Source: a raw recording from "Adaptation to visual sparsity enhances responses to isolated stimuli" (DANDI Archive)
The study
The authors image genetically targeted neurons of the motion-vision pathways in the optic lobe of living, head-fixed Drosophila by two-photon microscopy while the fly views light and dark patterns. They ask whether and how these neurons adapt to stimulus sparsity, that is, whether contrast changes are rare and isolated or dense.

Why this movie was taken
It is one of many recordings in the collection, not chosen for what it shows, and may be uneventful. Mi1 neurons (ON-pathway medulla cells) of a female, 2-7 days old, express GRAB-ACh3.0 (brighter = more extracellular acetylcholine at the cells; genotype w-/+; GACh3.0/+; R19F01/+). One optic-lobe plane. Top: fluorescence. Bottom: difference from each pixel's median in the clip (grey none, white brighter, black dimmer). It covers 0-59.62 s of a 15 min recording, 156 frames, each averaging 5 raw frames (about 0.38 s at the stated 13 frames/s; the file also states 3). Background was subtracted per frame, images smoothed and enlarged 2x; contrast is fixed. We did not correct bleaching or add motion correction. Speckle is photon noise; paired black and white edges may be tissue motion; faint stripes may be stray stimulus light. Stimulus identity and times, and spatial scale, are not recorded; the picture may be rotated or mirrored.

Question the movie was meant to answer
Does the acetylcholine signal at Mi1 cells change during visual stimulation, and if so, where and when?

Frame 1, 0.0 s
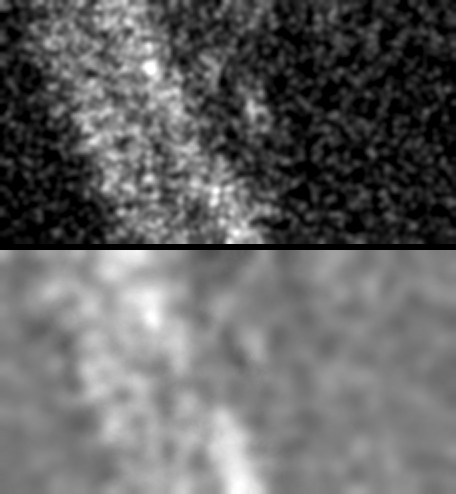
Mi1 neurons repeat once per column of the fly's medulla, so their arbors line up into layers. Known work places these near M1, M5 and M9-10. Light increments reduce glutamate release from L1, which relieves Mi1 of inhibition through glutamate-gated chloride channels. Mi1 then depolarizes and releases acetylcholine onto targets including the T4 motion detectors. GRAB-ACh3.0 on the Mi1 membrane reports acetylcholine just outside the cell. That could come from Mi1 itself or from cholinergic neighbours such as L5 or Tm3, so the sensor does not measure Mi1 voltage or identify the releasing cell. The experiment asks whether this release follows visual contrast and whether it adapts.

Here the sensor-bearing neurites form a broad oblique band, brightest along one flank, with fainter patches beside it. These are probably medulla layers cut by the plane, but I cannot assign layer numbers. Most of the band sits above its own clip median, most strongly at one spot on the brighter flank and along that flank's lower end, while the tissue outside stays near neutral. Acetylcholine may therefore be elevated at the start, but undecayed bleaching would also brighten the most sensor-rich neurites. A later drop that reverses would favour acetylcholine; a steady decline would favour bleaching.

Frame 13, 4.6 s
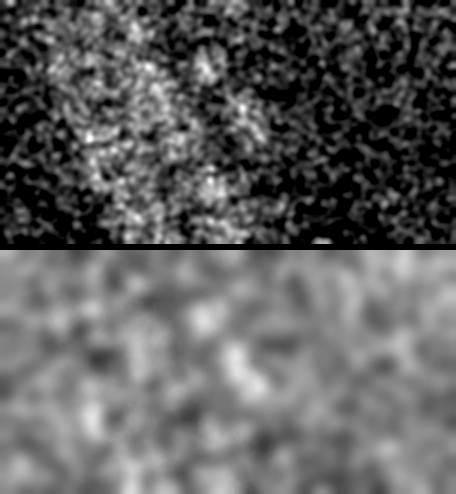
Acetylcholine around the main band of Mi1 neurites probably falls from a raised start and then jumps at 4.2 s, when the whole band brightens to about a quarter above its usual level for a single frame. The initial excess shrinks to a weak remainder by about 2 s; fast early bleaching, settling, or recovery from earlier light could each cause that.

The jump is different. Speckle outside the labelled neurites strengthens in the same frame, as expected if light from the stimulus screen leaks in, so a light increment probably drove release from Mi1 or cholinergic neighbours. The leak does not itself explain the rise: the band gains several times more than the tissue beside it, and at 4.6 s it is nearly back at its median although the speckle is still strong. Release at light onset that does not last through the light would look like this, although one event cannot establish it.

The two small patches instead grow more distinct between 1.5 and 4.6 s, through local acetylcholine or neurites drifting into the plane.

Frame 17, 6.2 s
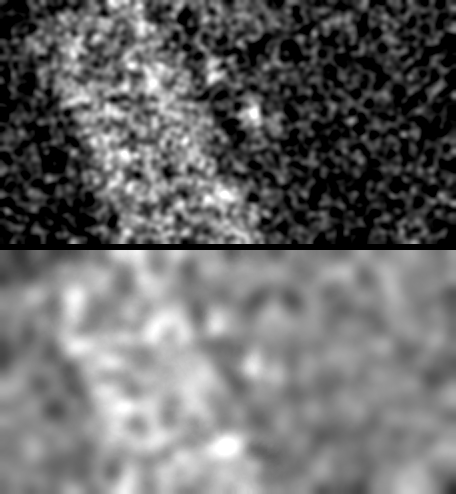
Acetylcholine around the main band of Mi1 neurites probably rises again, reaching about a third above its usual level at 6.2 s. The band sits at or slightly below its median at 5.0-5.4 s, as the speckle outside it subsides. A patchy excess begins at 5.8 s, mainly in the upper half, and by 6.2 s it covers most of the band, in the frame where the speckle returns.

This repeats the pairing at 4.2 s, about 1.9 s later, as expected if the screen brightens at regular intervals and relieves Mi1 of its L1-driven inhibition. The exact order is not resolved at 0.38 s per frame, because the patchy excess starts one frame before the speckle. Leaked light cannot account for the rise, since the surroundings stay near neutral and the band was dim at 4.6 s under the same speckle. Because the signal recovers, bleaching cannot explain the band's history either.

Movement remains a smaller rival: the neurites shift one way at 5.0 s and slightly the other way at 6.2 s. The two small patches stay above their medians without rising with the band.

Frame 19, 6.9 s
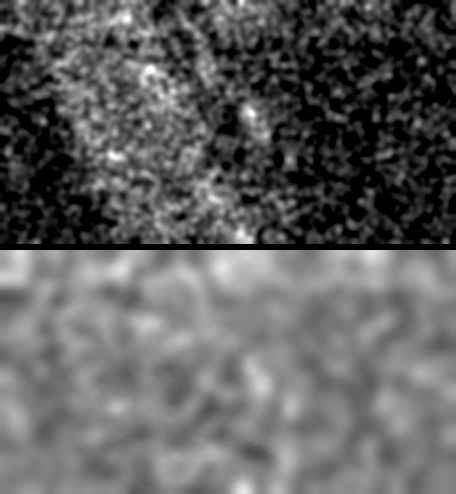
Acetylcholine around the main band of Mi1 neurites is not held at the 6.2 s level: most of the excess is gone by 6.5 s and little remains at 6.9 s. The speckle outside the band stays strong through both frames, so the fall happens while the screen is probably still bright. The same sequence followed the 4.2 s rise, which makes a transient response to light onset more likely than a signal that follows brightness. Mi1 or its cholinergic neighbours would release acetylcholine mainly at the increment, and acetylcholinesterase would then clear it.

The fall is fast for a sensor that must also let go of its ligand, and averaging over 0.38 s hides its true shape. Movement is a weak explanation for the loss, because the neurites hardly shift sideways between these frames. The two small patches change shape but stay above their medians, so they do not share the band's time course.

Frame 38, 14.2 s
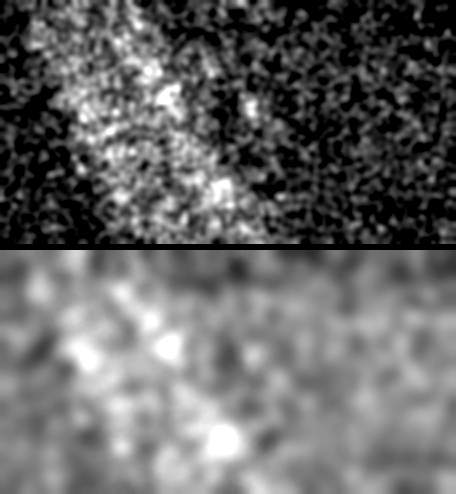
Acetylcholine around the main band of Mi1 neurites probably pulses at each of four further light onsets, at 8.1, about 10.0-10.4, 12.3 and 14.2 s. Each time most of the band rises together with the speckle outside it, and falls back while the speckle lasts its usual second or so. With 4.2 and 6.2 s, this makes six pulses spaced 1.9-2.3 s apart, as expected from a screen that is bright for about 1 s in every 2 s. Between pulses the band returns to its median or slightly below.

Such synchrony across many columns fits a wide-field light step driving the ON pathway. The 14.2 s pulse reaches about a third above the usual level and is strongest at discrete spots on both flanks, perhaps columnar arbors or clusters of release sites. The nearest small patch gains little.

The neurites also move at times, as when a dark strip opens along the brighter flank at 9.2 s, but movement does not follow the 2 s cycle closely. The later pulses are not steadily weaker than the first, so no adaptation is evident so far; brief peaks are sampled too coarsely for a fine comparison.

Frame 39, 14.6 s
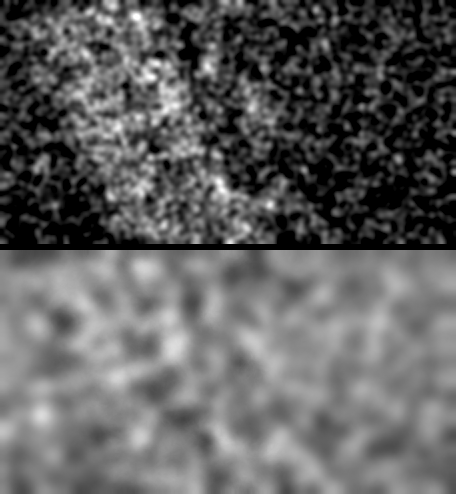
Acetylcholine around the main band of Mi1 neurites falls within one frame of the 14.2 s pulse, while the speckle outside the band, and so probably the light, is unchanged. By 14.6 s most of the band is close to its median, with a weak excess left at the middle spot on the brighter flank; the strong spots on the opposite flank and at the lower end have largely gone. The same early fall under continued light followed the previous onsets, which is what a transient ON response would produce.

Acetylcholinesterase clearing a brief release, with L1 and Mi1 responding mainly to the change in brightness, would explain it. Loss of leaked light would not, because that light has not gone. A bright streak replaces the dark sliver beside the lowest spot, and both small patches change shape, so some movement or photon noise is mixed in, but the fall repeats too regularly after onset to be movement alone.

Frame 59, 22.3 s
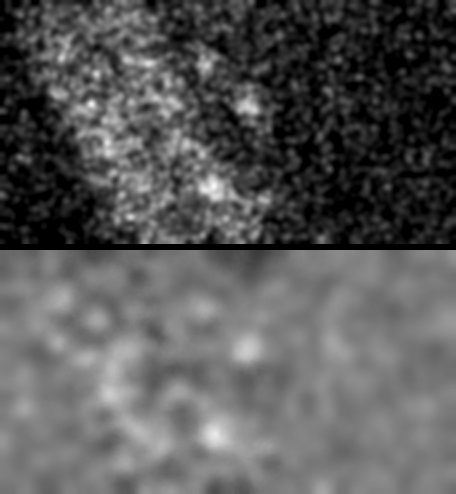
Acetylcholine around the main band of Mi1 neurites probably pulses once more at a light onset and then rises in a slower, different way. The speckle ends by 15.4 s and returns at 16.2-16.9 s, and the band lifts with it, most at 16.5 s. This seventh pulse is about 2 s after the sixth and is not clearly weaker, so the flashes show no adaptation here. From 17.3 s the speckle stays low, which suggests the flash train has ended.

The later rise needs no flash. The band lifts at 18.8 s, holds at about a third above its usual level until 20.8 s, chiefly in its middle and lower parts, and fades unevenly to near its median by 22.3 s. A dimmer or patterned stimulus that adds little stray light could drive such sustained release, but no light cue supports it.

Movement contaminates its start: the neurites slide toward the band's upper end and inward at 18.8-19.6 s, leaving a dark spot beside the lower patch. They are nearly back at 20.0-20.4 s with the band still raised, so sideways motion alone is insufficient; a change of depth is not excluded.

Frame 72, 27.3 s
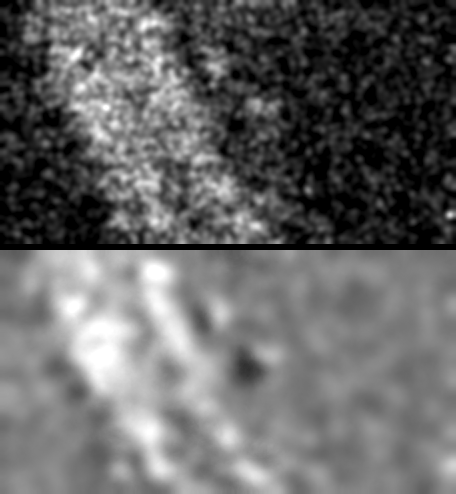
Acetylcholine around the main band of Mi1 neurites probably rises strongly at 27.3 s, beginning at the upper end. From 23.1 to 26.5 s the band stays near its median. At 26.9 s only the upper part lifts while the lower half is slightly below its median; by 27.3 s both flanks and the interior are raised, to almost half above the usual level, and the lowest end still lags. Sequential activation of neighbouring columns would give this order, as when an edge or bar of light crosses the part of the visual field they map. No strong speckle accompanies it, so this is not another of the 2 s flashes.

The neurites move at the same time. Both small patches shift away from the band, by roughly a fifteenth of its width, leaving dark spots behind them, and a dark rim appears along the band's opposite edge. A sideways shift should brighten one flank and darken the other, yet both gain, so acetylcholine or movement in depth is needed as well. The small patches gain little, which could mean layer-specific release or a difference in focus.

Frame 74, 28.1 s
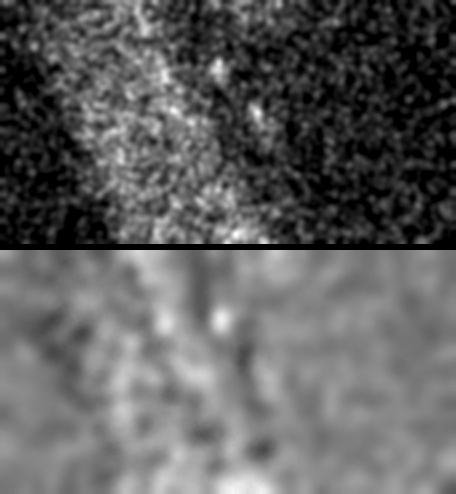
Acetylcholine around the main band of Mi1 neurites probably passes from the upper columns to the lower ones and then fades. At 27.7 s the upper and middle band has lost most of its excess while the lower ends of both flanks reach their peak; by 28.1 s a modest excess remains, chiefly at the lowest end of the brighter flank. With the upper-end start at 26.9 s, the signal has travelled the length of the visible band in about 0.8 s. Columns map visual space in order, so a moving light edge or bar would activate them in sequence, and acetylcholinesterase would clear each column's transmitter behind it.

Movement does not reproduce this course. The small patches show the neurites equally displaced at 27.3, 27.7 and 28.1 s, with dark slivers on their band side throughout, while the signal moves and then falls. The neurites do begin sliding along the band toward its lower end by 28.1 s, and a tilt in depth could shift the bright zone, so that rival is weakened rather than excluded.

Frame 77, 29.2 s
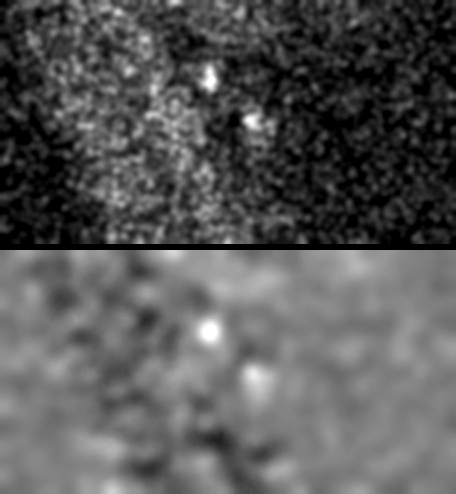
Acetylcholine around the main band of Mi1 neurites is probably back at or below its usual level once the excess has reached the lower end. That last excess is gone by 28.5 s, and the band stays somewhat below its median through 29.2 s. Clearance by acetylcholinesterase behind a travelling response fits this. The mild dip could mean reduced release after the stimulus, but it coincides with a change of position.

At 28.5 s the neurites are still displaced sideways, though the band is already dim, so that displacement does not brighten the band. They then return only partly toward the band and slide along it toward its lower end. As they do, both small patches become compact and very bright while the band dims, so neither bleaching nor a general gain change explains both. Separate acetylcholine signals in two layers could, but neurites refocusing as they slide is simpler, and it may account for the dip as well.

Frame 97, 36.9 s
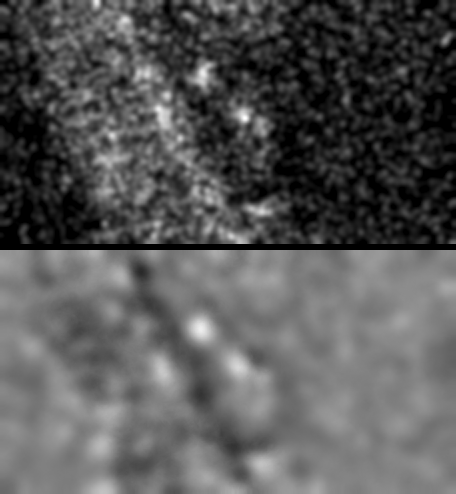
Acetylcholine around the main band of Mi1 neurites shows no band-wide rise here. The band stays near or mildly below its median through 35.8 s, with only a patchy dip in its upper half at 30.4 s. Lower tonic release, slow bleaching or a changed focus could each explain this.

The two small patches remain above their medians for nearly 8 s, although their shape and brightness vary. Maintained acetylcholine in another layer is possible, but neurites resting in better focus since 29.2 s is simpler, because the lower patch also shifts at 30.4 s with a dark spot beside it.

At 36.9 s the tissue probably slides in the direction opposite to the 27.3 s displacement. A dark strip opens along the brighter flank's outer edge, spots brighten just inside it, the band's far edge lightens and both patches move toward the band. This shift redistributes signal without lifting the whole band, so the 27.3 s brightening needed more than sideways motion: acetylcholine, or movement in depth.

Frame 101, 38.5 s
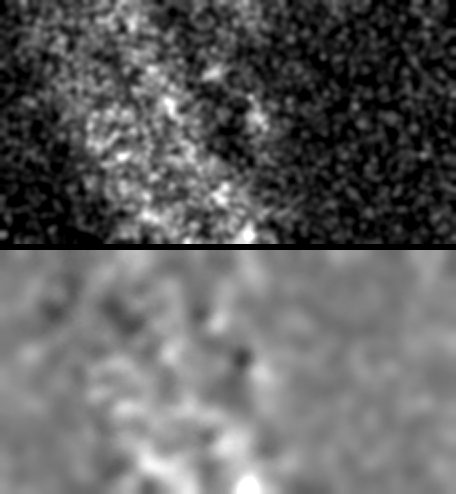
Acetylcholine around the lower half of the main band of Mi1 neurites probably rises first in a new episode. By 37.3-37.7 s the tissue has largely undone its 36.9 s slide and the band is near or mildly below its median. The lower half then lifts at 38.1 s and strengthens at 38.5 s, most at the lowest end of the brighter flank, while the upper band stays near its median with dark patches. This is the reverse of 26.9-27.3 s, when the upper end led. Columns activated in the opposite order, as by a light edge or bar entering from the other side of the visual field, would produce it.

The neurites shift away from the band from 38.1 s, leaving dark spots beside the patches, much as at 27.3 s. However, the same kind of shift came with upper-end brightening then and comes with lower-end brightening now, so displacement alone does not set where the signal appears. A tilt or depth change favouring the lower end remains possible. The patches' loss of their long-held excess supports focus over maintained acetylcholine.

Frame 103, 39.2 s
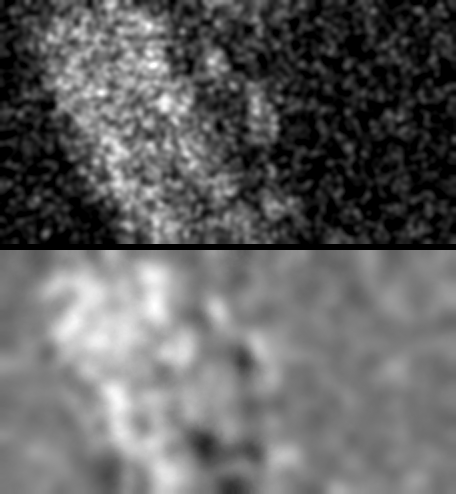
Acetylcholine around the main band of Mi1 neurites probably spreads upward through successive columns. At 38.8 s the excess fills the lower half and runs along the brighter flank while the top stays near or below its median. By 39.2 s the upper band is the strongest part and the lower end has faded, most clearly on the brighter flank. The rise that began at the lower end at 38.1 s has thus crossed most of the band in about a second, in the opposite direction to the passage at 26.9-28.1 s. A contrast edge crossing columns in order fits better than release in one fixed subset of columns.

Movement adds detail to this but does not make it. The small patches fade and are nearly back in their usual sideways position at 38.8 s, when the lower half is strongly raised. They then reappear displaced from the band at 39.2 s, with dark spots beside them. Neurites moving through the plane can explain the darkened spots on the lower flank, but an orderly upward progression through all levels of the band is harder to get that way.

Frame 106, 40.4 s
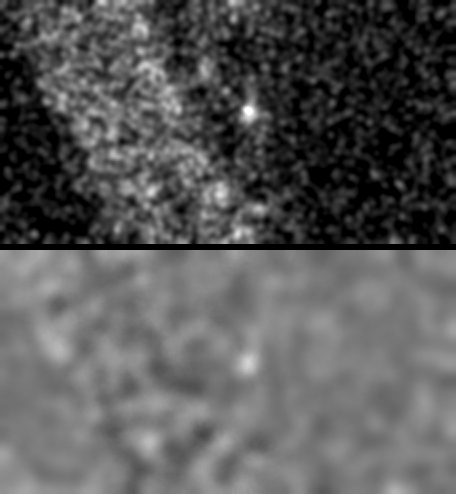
Acetylcholine around the main band of Mi1 neurites probably completes its upward passage and then clears. At 39.6 s the excess is greatest at the upper end and has mostly left the lower half; by 40.0 s only the upper part is modestly raised, and by 40.4 s the whole band is near its median. Counted from the lower-end start at 38.1 s, the wave takes about 1.5 s to cross the visible columns. Acetylcholinesterase clearing each column's release, with sensor unbinding adding delay, would leave such a fading trail.

The tissue is displaced most at 39.6 s: the brighter flank and both small patches leave dark strips on their band side and brighten on the other. It slides back by 40.4 s, so the final decline overlaps the return and is not a clean measure of clearance. But the lower half had already faded while the displacement was at its greatest, which movement sideways does not explain. The lower patch's compact bright spot at 40.4 s is too isolated and brief to call release.

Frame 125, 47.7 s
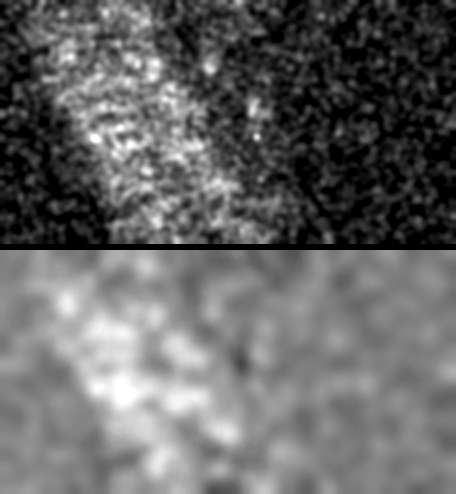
Acetylcholine around the main band of Mi1 neurites probably rises again from the lower end. From 41.5 to 46.9 s the band stays patchily near or below its median. At 47.3 s the lowest part rises strongly while the upper half remains at its median; by 47.7 s most of the band is raised, to over two fifths above the usual level and most in the middle. This repeats the order seen at 38.1-39.6 s and suggests another stimulus edge or bar moving across the columns in that same direction.

The start is nearly free of movement: at 47.3 s the small patches sit close to their usual sideways position, with no paired edges along the flanks. Only by 47.7 s has the lower patch shifted away from the band, leaving a dark spot and gaining little. The opposite displacement at 41.9-42.7 s produced scattered light-dark pairs without lifting the band. Release therefore explains the onset better than sideways motion, although motion in depth is not measured. The neutral surroundings argue against added light as the source of the signal.

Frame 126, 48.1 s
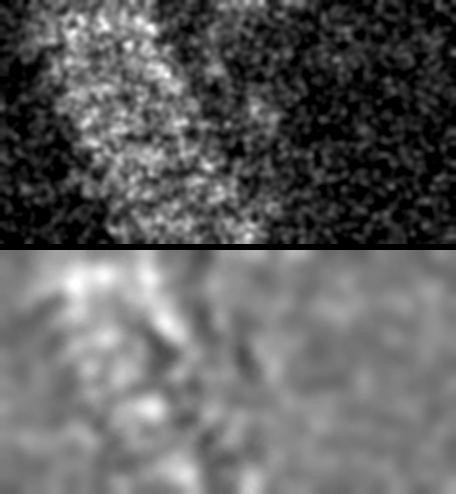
Acetylcholine around the main band of Mi1 neurites probably moves on to the upper columns at 48.1 s as it falls in the middle and lower ones. The strongest mid-band site drops to a modest excess and the brighter flank loses most of its excess below, while both flanks brighten near the top. The sequence is therefore lower end at 47.3 s, middle at 47.7 s and upper end at 48.1 s, so release travels the visible columns in about 0.8 s rather than fading as one uniform pulse. A moving stimulus edge or bar would cause this, through columns that map visual space in order.

The tissue is displaced at the same time: the brighter flank pairs a bright outer streak with a dark strip just inside it, and the lower patch keeps a dark spot on its band side. Those edges are movement and should not be read as local release or loss. Movement does not readily explain the steady upward progression, which began before the displacement.

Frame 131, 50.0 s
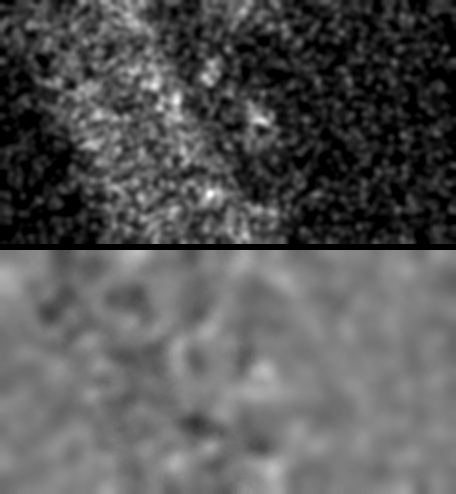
Acetylcholine around the main band of Mi1 neurites probably falls back to its usual level before the tissue returns to place. By 48.5 s nearly all the excess is gone, including the upper end that was bright at 48.1 s. The brighter flank still carries a bright outer streak beside a dark inner strip, and both small patches keep dark spots on their band side. Decay during sustained displacement means that a sideways shift in this direction does not by itself lift the band.

The upper end, reached last, fades within about 0.4 s, which suits acetylcholinesterase clearing a brief release as the stimulus leaves those columns. Neurites moving in depth could dim the band too, but they would also have had to produce the upward progression that came before. Release is therefore clearly the simpler account.

The flank's paired edge breaks up by 48.8 s and the displacement shrinks by 49.2 s. The neurites shift outward again at 50.0 s with the band still below its median, and the lower patch's brief brightening at 49.6 s does not spread.

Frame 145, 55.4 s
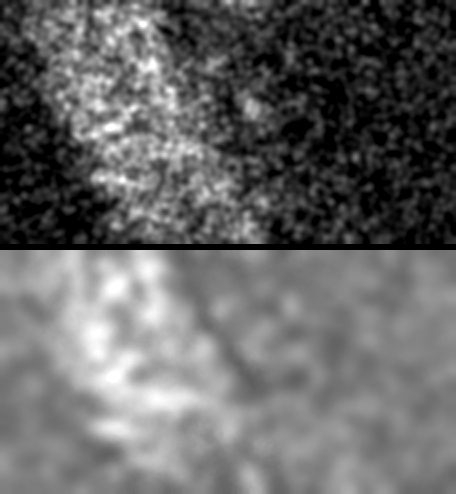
Acetylcholine around the main band of Mi1 neurites probably rises twice here, weakly and then strongly. From 50.0 to 53.5 s the band stays near or below its median. At 53.9-54.6 s the middle and lower band lift modestly, and by 55.0 s little is left. Then at 55.4 s most of the band rises within one frame, to over two fifths above its usual level, with the lowest end lagging. Upper and middle columns leading is the order seen at 27.3 s and the reverse of 38.1-39.6 and 47.3-48.1 s.

Release driven by a stimulus edge or bar crossing the columns fits this, and a reversed direction of stimulus motion would explain why the leading end changes between episodes. The weaker lift at 53.9-54.6 s could be a separate response, but the tissue shifts away from the band by 54.6 s and darkens the far edge, so it is less secure. At 55.4 s the neurites have moved back toward their usual sideways position, and the line along the brighter flank's outer edge is narrow, so the strong rise does not depend on a large displacement. Movement in depth remains unmeasured.

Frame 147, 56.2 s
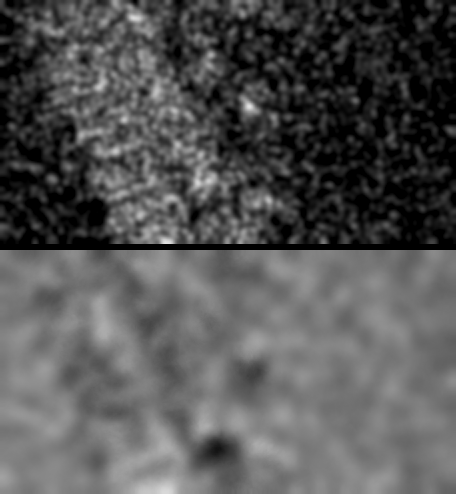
Acetylcholine around the main band of Mi1 neurites probably passes to the lower columns and then clears within 0.8 s of the 55.4 s peak. At 55.8 s the upper and middle band has lost most of its excess while the lower ends of both flanks, which had lagged, become the brightest part. By 56.2 s most of the band is near or mildly below its median, with only its lowest edge still bright. The same upper-before-lower order occurred at 27.3-27.7 s, so a contrast edge crossing the columns in that direction is the simplest cause, followed by clearance through acetylcholinesterase.

The tissue also moves: at 55.8 s the lower small patch has a dark strip on its band side, and at 56.2 s this patch and the lower brighter flank leave dark spots below them, showing a slide toward the band's upper end. The deep dark spot is therefore displaced neurites rather than acetylcholine loss. Tilting through the plane could help shift the bright zone, but it would have to mimic a column-by-column order in both directions across episodes.

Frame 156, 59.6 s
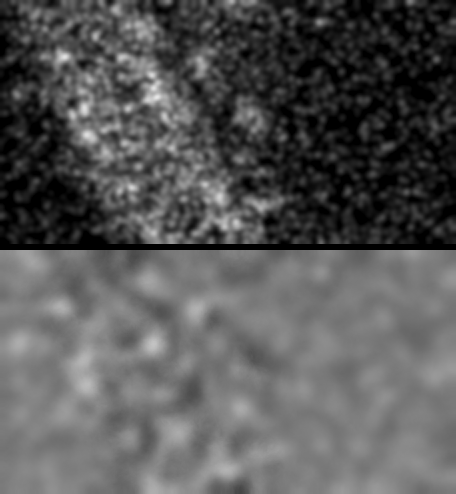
Acetylcholine around the main band of Mi1 neurites shows no new band-wide rise in these last 3.4 s. The band stays patchily near or mildly below its median, so the 55.4-55.8 s response leaves no lasting elevation. One site on the upper brighter flank brightens at 57.3 s, fades by 57.7 s and returns at 59.2 s, weaker at 59.6 s. A columnar arbor receiving local release could do this, but a sensor-rich neurite crossing the plane is at least as likely, since a dark area lies beside it at 59.2 s.

The neurites stay displaced toward the band's upper end for much of this time: the lower patch's dark spot persists to 57.3 s, the one on the lower flank reappears at 58.5 s, and both are weak by 59.6 s. This movement lifts nothing across the band, which again separates displacement from the earlier responses.

Ending near the median argues against strong steady bleaching over this minute. The earlier pulses at light onset and the later waves along the columns are best read as visually driven acetylcholine signals, while the band now sits at its resting level between responses.

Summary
Mi1 neurons carry ON signals through each medulla column. Light increments relieve them of L1-driven inhibition; in other work this ON selectivity arises across several synapses through both glutamate-gated chloride channels and GABA receptors [PMC6845231]. Mi1 and its neighbour Tm3 are probably cholinergic and excite T4 [PMC5435463]. GRAB-ACh3.0 on Mi1 membrane senses acetylcholine from either, and acetylcholinesterase ends the signal.

After an initial fall, the main band of Mi1 neurites pulses seven times, at 4.2, 6.2, 8.1, 10.0-10.4, 12.3, 14.2 and 16.2-16.5 s. Each pulse begins when speckle outside the neurites jumps, probably because light leaks from the stimulus screen, which is bright for about 1 s in every 2 s. The band rises by roughly a quarter to a third and falls within one or two frames while the light stays on: a transient ON response.

A slower rise at 18.8-20.8 s has no light cue. Later the signal crosses the band as a wave: from upper to lower end at 26.9-28.1 s, lower to upper at 38.1-40.0 and 47.3-48.1 s, and upper to lower at 55.4-55.8 s. Peaks reach about two fifths above the usual level. Between episodes the band returns to or slightly below its median.

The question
Yes: acetylcholine at Mi1 neurites probably changes with visual stimulation, across most of the main band. The early pulses follow the stray-light onsets, and four other flies recorded in this study show the same light timing and matching pulses. The leak itself is not the signal, because the band dims while the light continues and the surroundings stay near neutral. The later waves recur within about 2 s of the same times in other flies, and three of the four show the same four directions along the band in the picture; the fourth matches only the first two. A shared moving stimulus, such as a bright edge or bar crossing the visual field, is the simplest cause, although the file does not name it.

Tissue movement accompanies several waves but does not explain them: the 47.3 s rise begins with little sideways displacement, and the band is dim at 28.5 and 48.5 s with the tissue still displaced. Movement in depth cannot be measured in one plane. The seven flash pulses do not weaken progressively, so no adaptation is visible at this sampling. Whether sparse and dense contrast are treated differently cannot be told from this minute.

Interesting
1. The pulses fall while the screen is still bright. The ON pathway may signal the increment more than the light level, or clearance may outpace continued release. Confidence in the transient shape is high, in its cause low. Faster imaging with longer flashes, with and without an acetylcholinesterase blocker, would separate them.

2. The waves reverse direction between episodes, crossing the visible columns in about 0.4-1.5 s. This suggests retinotopic release driven by motion in opposite directions. Confidence is fairly high, because other flies share the timing. Receptive-field mapping and the stimulus file would test it.

3. The two small patches show no clear flash response, although they are too noisy to exclude a small one. They may lie in another layer or be neurites away from release sites. Confidence is low. Volumetric imaging with a structural marker and an acetylcholine-insensitive sensor would test it.

4. Tissue displacement often coincides with the waves. Moving patterns may make the fly move; octopamine, which mimics effects of locomotion, modulates motion-sensitive neurons in other flies [PMC3810598]. Confidence in a behavioural cause is low. Filming the fly would show whether movement follows the stimulus.

